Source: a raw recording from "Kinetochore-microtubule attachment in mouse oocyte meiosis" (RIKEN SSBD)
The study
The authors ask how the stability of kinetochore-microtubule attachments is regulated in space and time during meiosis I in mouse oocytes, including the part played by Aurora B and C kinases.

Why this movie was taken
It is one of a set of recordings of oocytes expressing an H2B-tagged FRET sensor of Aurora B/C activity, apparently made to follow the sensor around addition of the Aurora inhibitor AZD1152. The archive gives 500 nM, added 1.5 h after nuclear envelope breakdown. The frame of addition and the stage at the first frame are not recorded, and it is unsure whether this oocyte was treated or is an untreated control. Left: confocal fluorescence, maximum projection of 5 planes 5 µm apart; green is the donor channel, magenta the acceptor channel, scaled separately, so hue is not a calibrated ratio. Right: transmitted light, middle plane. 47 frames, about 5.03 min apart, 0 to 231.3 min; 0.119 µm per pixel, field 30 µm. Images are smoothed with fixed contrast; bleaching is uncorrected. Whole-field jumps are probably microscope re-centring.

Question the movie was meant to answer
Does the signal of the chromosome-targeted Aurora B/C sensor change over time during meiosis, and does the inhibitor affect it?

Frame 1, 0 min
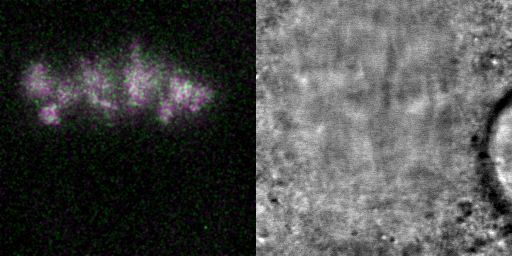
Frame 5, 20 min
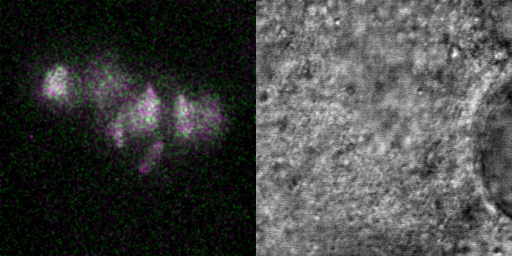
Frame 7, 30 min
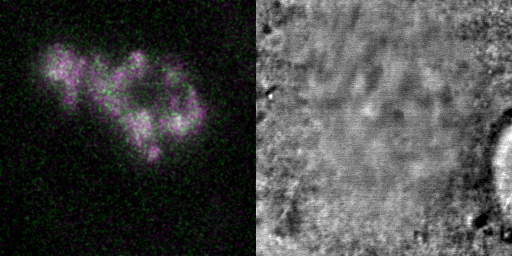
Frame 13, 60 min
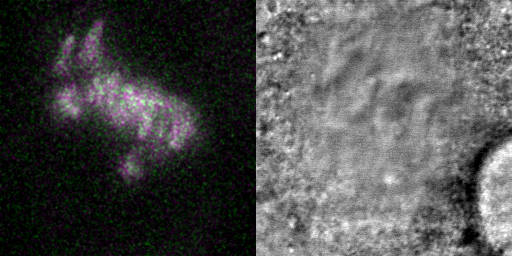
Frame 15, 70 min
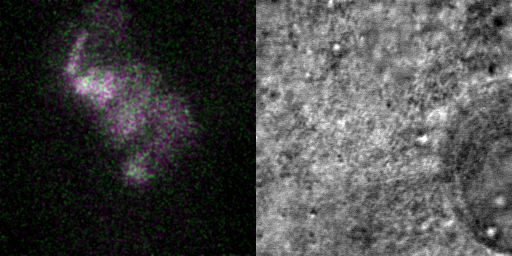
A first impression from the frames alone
The array's longest extent shrinks by about a third, which tilt alone does not easily explain. Seen: the greatest chromatin extent falls from about 22 µm at the start to about 20 µm at 60 min, 18 µm at 80-96 min, 15-16 µm at 146 min and 14-15 µm at 206-231 min, although the arrangement keeps changing. Inference: if a circular belt were only tilted from edge-on to face-on, it should show a disc of about the original 22 µm diameter. The final round array is much smaller, so the bivalents have probably drawn inward while the view also tilted. The apparent dispersal along the striations at 111-116 min could then hide real progress toward a plate. Known: in mouse oocytes a prometaphase belt of bivalents moves inward to a plate. Caveat: an elongated, non-circular belt could be foreshortened by tilt about another axis.

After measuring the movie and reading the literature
Belt of egg chromosomes tightens as it tilts
In this one mouse egg the group of chromosomes looks about a third narrower after four hours while its view turns from side-on towards end-on, most simply because the chromosomes moved inward from a ring to a plate as is already known, although its depth was never measured.

What could not be done comes first: only maximum projections of five planes 5 µm apart were available, so the depth of the chromosome array was never measured, and the raw-stack test the first reader asked for could not be run.

In mouse oocyte meiosis I, paired homologous chromosomes (bivalents) gather in a belt around the forming spindle and then move into a filled plate. The reader saw the array of this oocyte lose about a third of its longest dimension and argued that tilt alone could not explain it.

The projected shrinkage is real in this one oocyte. Over 39 in-focus frames the longest diameter falls from 23.0 to 16.4 µm; across four thresholds the loss is 27-34%. The span between chromosome peaks falls from about 20 to 12.6 µm. Brightness rises, so fading is not the cause. The short dimension grows from 8 to 13-14 µm, so the view also turns. Early shrinkage is not clean: some widening is already present by 50-60 min, and frame 14 springs back to 21.9 µm.

A circular belt keeps its diameter at any tilt, so simple tilt fails. An elongated rigid belt is harder to dismiss: foreshortened, it gives 13.7 x 11.4 µm, and its peak spans match the late frames. I therefore simulated both. Compact plates tilted 0-20 degrees resolve 20 blobs, turned elongated belts 10-13; the last four in-focus frames show 16-20. That favours a real plate, but frames 30, 32 and 36 show only 13-14, and the simulation assumes parallel rods. A blob-orientation test failed its check on real edge-on frames and is discarded.

Of three sister movies, one repeats it: L15, nearly face-on, contracts from 23 to 16 µm with hull area falling 245 to 177 µm2 by 121 min before it elongates. Two go the other way: L21 and L20 spread to about 30 µm, clipped by the field, and compact only late. So 2 of 4 oocytes tighten steadily. Treatment is unknown, and display ratios cannot settle it.

The biology is established. PMC12457643 describes the prometaphase belt, its conversion to a plate as the spindle elongates, and chromosomes moving to the inner equator. What remains is a projected size curve for one oocyte. The source abstract does not mention array size; its text could not be opened. The reader's idea that dispersal at 111-116 min hides plate formation is untested.

I put inward congression plus tilt at about 80%, and rigid tilt of an elongated belt at about 14%. The finding is sound but ordinary.

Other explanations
1. A rigid elongated belt whose long axis turns into the optical axis, about 14%. For: 21 x 12 µm turned 60 degrees measures 13.7 x 11.4 µm; peak spans match the late frames; some middle frames have low blob counts. Against: the 16-20 blobs in the last four in-focus frames versus 10-13 simulated, with the caveat that the simulation uses parallel 5 µm rods, which favours overlap when tilted. Not excluded.
2. Imaging artefact (defocus, bleaching, threshold, clipping), about 3%: the trend survives exclusion of eight frames and four thresholds. The sparse-plane projection itself cannot shrink a disc in the image plane, but it does discard depth, which is why rival 1 survives.
3. Chromatin compaction without movement, about 3%: peak-to-peak span shrinks too.
4. Drug effect: cannot tell. L8's display donor/acceptor ratio is flat (0.84-0.92); L15's halves from 1.47 to about 0.7 in about 45 min. Contrast is set per movie and there is no treatment label.

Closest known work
PMC12457643 (opened, passages), nearest: mouse oocyte chromosomes congress to the rim of the future equator as the prometaphase belt (citing Kitajima 2011), then form the metaphase plate as the spindle elongates; it also mentions chromosomes moving to the inner equator (citing Takenouchi 2024). Same: belt-to-plate with inward movement. Differs: the passages I read gave no belt-diameter curve; it uses 3D reconstruction. Left as new: nothing in kind, only a projected size curve for one oocyte.
PMC7253481 (opened, passages): same group, spindle bipolarization; no belt text matched.
PMC6063951 (abstract only): Aurora-dependent rotation of bivalents, not array size.
Kitajima 2011 and Takenouchi 2024: not opened; the former not directly available, a search for the latter did not return it.

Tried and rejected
Bleaching or threshold drift: rejected. Defocus: eight frames excluded, trend remains. Tilt of a circular disc: rejected by simulation. Tilt of an elongated belt: disfavoured by late blob counts, not rejected. Blob-orientation coherence: discarded because simulated edge-on belts did not match real ones. Defocused frames as a depth probe: stage shifts unknown, no conclusion. Treatment from colour ratio: not possible.

